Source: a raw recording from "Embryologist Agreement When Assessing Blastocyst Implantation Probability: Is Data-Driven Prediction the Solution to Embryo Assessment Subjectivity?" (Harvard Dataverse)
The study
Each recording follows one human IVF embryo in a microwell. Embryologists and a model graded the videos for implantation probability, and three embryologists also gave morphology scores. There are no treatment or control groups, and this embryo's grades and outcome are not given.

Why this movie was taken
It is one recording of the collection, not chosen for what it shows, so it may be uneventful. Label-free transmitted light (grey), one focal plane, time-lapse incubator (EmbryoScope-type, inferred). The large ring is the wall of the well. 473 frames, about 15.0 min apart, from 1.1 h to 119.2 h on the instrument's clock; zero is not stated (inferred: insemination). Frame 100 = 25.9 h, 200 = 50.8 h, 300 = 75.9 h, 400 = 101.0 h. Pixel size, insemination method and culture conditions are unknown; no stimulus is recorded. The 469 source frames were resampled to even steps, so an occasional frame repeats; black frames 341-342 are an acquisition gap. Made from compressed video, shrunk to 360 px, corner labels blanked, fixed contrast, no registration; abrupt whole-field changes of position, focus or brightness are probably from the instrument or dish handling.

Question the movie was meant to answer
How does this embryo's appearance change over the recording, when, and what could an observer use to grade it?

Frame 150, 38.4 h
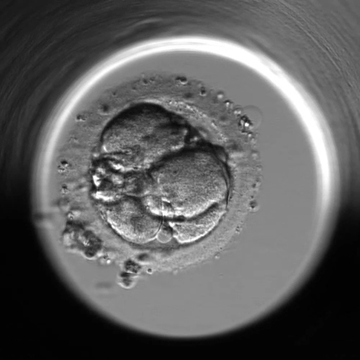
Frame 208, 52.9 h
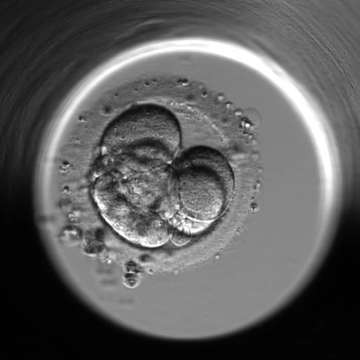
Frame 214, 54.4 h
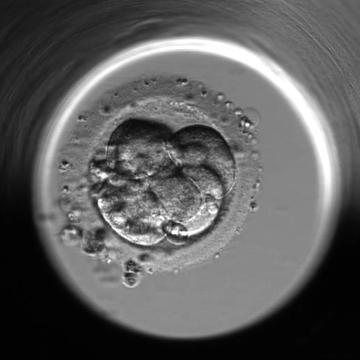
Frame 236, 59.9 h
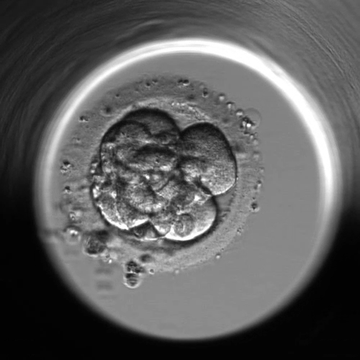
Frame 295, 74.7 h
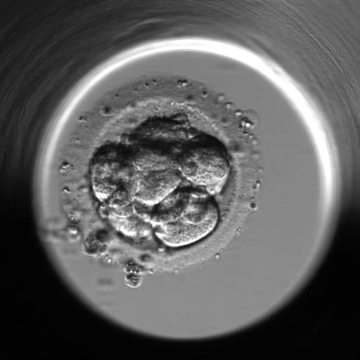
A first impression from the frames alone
One four-cell blastomere seems to pause for about 36 h, then divides as the next round begins. Seen: the four cells form within about 15 min (38.1-38.4 h). The front and upper cells divide at 52.6-54.1 h and the lower-left at about 57.6-57.9 h. The right cell keeps one broad contour to 74.2 h and looks divided only at 74.4 h. Inference: both early dividers probably come from the larger two-cell blastomere, and the late one from the smaller. The late cell may have skipped a cycle, held at a checkpoint, or re-replicated its DNA. It then divides within an hour of its lower-right neighbour, which suggests a shared release such as genome activation or a common rhythm. Established: asynchronous and arrested blastomeres are known in human embryos; a late restart of one cell is less often followed. Overlap makes the lineage uncertain.

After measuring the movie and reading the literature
The "paused" cell probably divided on time
One cell in one human IVF embryo seemed to wait 36 hours before dividing, but from 53 hours on it is about half the volume of the cell it was taken for, so it was most likely made by a normal division at about 53 hours and divided again about 21.5 hours later, which is ordinary.

The claim concerns one cell in one embryo, and the decisive test, a second focal plane or a nuclear marker, does not exist in this deposit. What follows is size evidence from one plane.

The first reader saw a cell at the right of a four-cell human embryo that kept one contour while its neighbours divided, and split only at 74.4 h. That would be a 36 h cycle ending in step with the next round.

Much of the description holds. Four cells appear around 38 h. The upper cell divides at frame 213 and the lower-left at 228; an upper-right cell keeps one contour until it splits at 294, and its neighbour follows at 297. Change traces peak at these frames.

What is not supported is the identity of the late cell. Between frames 207 and 208 (52.6-52.9 h) the large right-hand outline gives way to two smaller overlapping outlines. Their overlap looks like a separate sphere and thins to nothing as they slide apart.

Cleaving cells do not grow, so each division should halve the volume (established knowledge). The right-hand four-cell blastomere is 83-87 px across; one frame later the upper-right cell is 68-72 px, and at 290 it is 62-64 px. A second fit to computer-found edges, seeded from my contours, gives 83-85 px in 4 of 4 frames before and 67 px at 208, with 66-67 px in 4 of 4 frames at 288-291, and never finds the cell larger than its neighbour except at frame 293. A known eight-cell daughter is 59-61 px, and the four-to-eight-cell fall appears in 2 of 2 other movies measured.

Some numbers go the other way. At 293 the second fit gives 76 px; at 209-210 it is unstable; and an undivided cell would need a depth of 116-151 px, which is not wholly excluded. A paper using such movies cautions against exact volumes.

The best reading is that the cell arose on time and spent 21.5 h as an eight-cell blastomere. Implied cycles of 14.8 and 21.5 h sit on published means of 14.9 and 21.8 h (PMC5081708). Whether its neighbour is its sister is inferred, and I could not follow the front cell. Cause and mechanism are untested; a skipped cycle, checkpoint or shared release is not needed.

Projection of overlapping transparent cells into one plane could by itself produce the first reader's impression; compression and resampling to 360 px blur edges but would not halve a cell in one frame. A paused cell was recognised in 0 of 3 other movies, not fully traced. The record has no lineage data and the source paper was not available. I score this low.

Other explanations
1. One four-cell blastomere skips or delays a cycle by about 20 h (first reader). For: a single contour for 21 h; the crisp right-hand edge persists across 207-208; U at 293 fits 76 px; depth needed is not impossible. Against: outline falls to about half the volume in one frame, U is no larger than its neighbour, smaller size holds in 4 of 4 frames 288-291. About 8%.
2. Front and right cells both divided in the same interval; L came from the front cell and U is one daughter of the right. For: L's thick dark rim resembles the front cell's. Against: needs a further hidden division. About 20%; still no pause.
3. U lost half its volume as fragments. No matching new fragment mass seen. About 2%.
4. Shared release by genome activation. Untestable here and not needed: same-generation cells are expected to divide close together.

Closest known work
Nearest: PMC5081708 (opened): time-lapse genealogy of individual human blastomeres with cycle lengths at four- and eight-cell stages; this embryo's re-read cycles fall at its means. Differs: cohorts and full genealogies. Nothing is left as new here.
PMC7571684 (opened): order of third and fourth divisions traced with refractile bodies and related to inner cell mass; no paused cell in the passages read.
PMC11151110 (opened): larger two-cell blastomere usually divides first; warns that such movies do not allow accurate volumes.
PMC4122070 (abstract only): overlap of transparent blastomeres makes single-image recognition hard.

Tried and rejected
Inner sphere at 208-213 as a separate small cell: rejected, its edges continue U and L and it thins as they part. A check fits: rejected for a scale error. My first argument that an undivided U would be impossibly deep: withdrawn, it holds only for the larger four-cell volumes. Quadrant peaks alone cannot assign the 207-209 event to one cell. Counting all cells at 58-72 h and tracing the front cell after 208: not possible in this plane.

